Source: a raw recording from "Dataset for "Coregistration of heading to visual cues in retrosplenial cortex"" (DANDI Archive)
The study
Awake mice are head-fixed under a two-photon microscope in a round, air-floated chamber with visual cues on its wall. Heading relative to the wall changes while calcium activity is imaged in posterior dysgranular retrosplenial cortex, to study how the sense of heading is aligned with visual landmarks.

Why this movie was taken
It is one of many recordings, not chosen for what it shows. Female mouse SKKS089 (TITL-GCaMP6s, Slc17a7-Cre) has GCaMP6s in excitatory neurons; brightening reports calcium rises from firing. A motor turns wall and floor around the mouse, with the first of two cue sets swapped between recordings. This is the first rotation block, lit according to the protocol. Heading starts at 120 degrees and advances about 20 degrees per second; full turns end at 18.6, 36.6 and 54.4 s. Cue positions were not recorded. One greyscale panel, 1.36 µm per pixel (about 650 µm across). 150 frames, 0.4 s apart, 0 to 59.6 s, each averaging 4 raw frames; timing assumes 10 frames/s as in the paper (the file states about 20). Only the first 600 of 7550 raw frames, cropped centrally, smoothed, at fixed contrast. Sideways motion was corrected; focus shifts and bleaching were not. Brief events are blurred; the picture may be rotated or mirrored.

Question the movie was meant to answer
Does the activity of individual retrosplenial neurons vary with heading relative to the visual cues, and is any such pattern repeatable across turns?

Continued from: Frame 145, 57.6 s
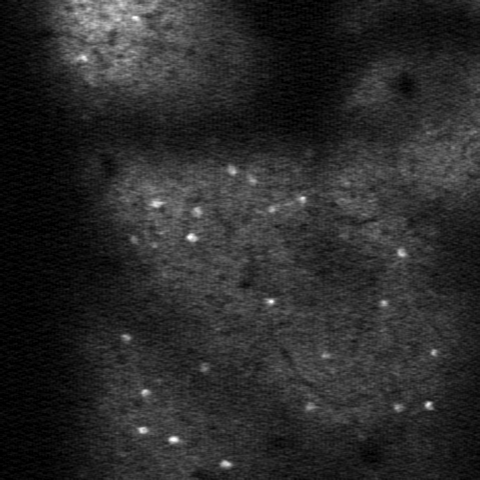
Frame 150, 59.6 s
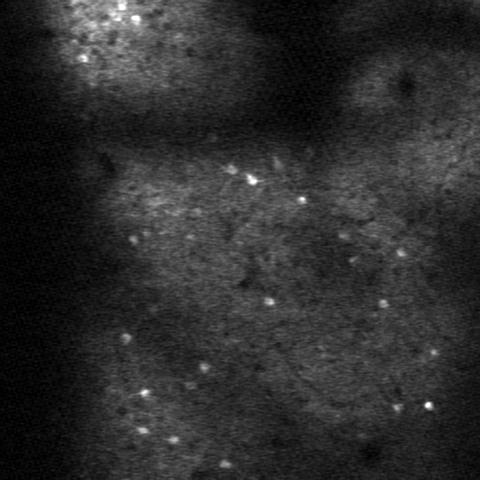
Excitatory neurons hand firing over once more as heading moves from about 186 to 227 degrees. Two central somata about 65 µm apart lose calcium signal in steps and have almost disappeared by 59.6 s, as expected if firing stopped and GCaMP6s decayed. The beaded, probably dendritic process beside an upper soma is lost sooner, by 58.8 s.

Against this, the dimmer member of the upper pair jumps at 59.2 s (219 degrees) and is intense with a thin process at 59.6 s, while its partner stays modest; repeated spikes probably drive this. One patch soma also surges at 59.2 s and others join at 59.6 s. Such opposite changes favour separate firing.

The far-side neuron seen near 200 degrees one turn earlier is silent, and so is the patch-edge soma that appeared with it; a patch soma that does brighten lies about 14 µm away and is a different cell. Both matches therefore fail. Across three turns activity keeps turning over, but cells strong on more than one turn peak within 30 degrees of their earlier heading only as often as chance predicts, about one time in six. Reliable heading tuning is not supported at the population level here.

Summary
Excitatory retrosplenial neurons fired in a sparse, changing set: spikes let calcium in, GCaMP6s brightened, and the signal faded over seconds once firing slowed. With the head fixed and the wall turning, any heading signal had to come mainly from the cues or from the mouse's own movements. About ten somata stood out at 0.0 s. Others then rose and fell separately: one that brightened from 0.4 s had fallen to a third of its peak by 2.8 s, and a partly different set was active by 8.0 s. New groups followed near 15.6, 26.4 and 34.0 s, intermixed and without a travelling wave. The population pattern lost its resemblance to itself within about 10 s. On top of this, the whole field brightened and dimmed together, for example at 40.4 and 56.8 s. The falls came without loss of sharpness, so defocus does not explain them. By 59.6 s firing had moved again, with one of an upper pair intense.

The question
Individual neurons' activity changes while heading changes, but it does not repeat reliably across the three turns. Of 196 bright spots, 10 were more repeatable than turns shifted against each other at the 5% level, which is the number chance predicts. Neurons strong on more than one turn peaked within 30 degrees of their earlier heading 18% of the time, against 17% by chance. The population pattern was no more alike after one full turn than after other delays. The comparison can find tuning: it picked out all simulated tuned cells, and in a recording from another mouse (SKKS088) 11% of spots passed. Two neurons are worth following. A soma at the lower edge of the brightest patch was bright near 263 to 286 degrees on the first turn, 280 to 336 on the second and 207 to 303 on the third. A lower far-side neuron rose between about 160 and 210 degrees on the last three passes, but also near 70. With so many cells tested, either could be chance. Several predicted repeats failed, including the central pair of 10.4–13.6 s and the four cells near 257–280 degrees. Three turns, unmeasured movement and saturated bright cells cannot exclude weak tuning, and cue locking cannot be tested without cue positions.

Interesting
1. One neuron at the lower edge stays visible in almost every frame, at all headings, though its signal varies about fourfold. It could fire tonically, perhaps with arousal, on top of a high resting signal. I am sure of the persistence, unsure of the cause. Test: electrophysiology, or a red structural marker with pupil and movement tracking.

2. Neuropil and most cells rise and fall together by about 15–20%, every 2.4 to 3.2 s after 40 s, at unrelated headings. This could be shared drive, such as arousal or movement, or an optical change that comes with movement; axial shifts of several microns do occur in awake mice (PMC7318612). I am sure of the synchrony, unsure of the cause. Neighbours within 40 µm sometimes seem to alternate, but no more often than distant pairs. Test: a static red marker imaged with movement and pupil.

3. Some neurons, including one in the lower field that appears near 30 s and stays, signal only in the second half, across different headings. They may be recruited gradually as the cues become familiar, but the fine structure of the tissue also changes slightly and lastingly around 30–35 s, so a small shift of the imaging plane may bring them in. Low confidence. Test: use the remaining raw frames with volumetric imaging.

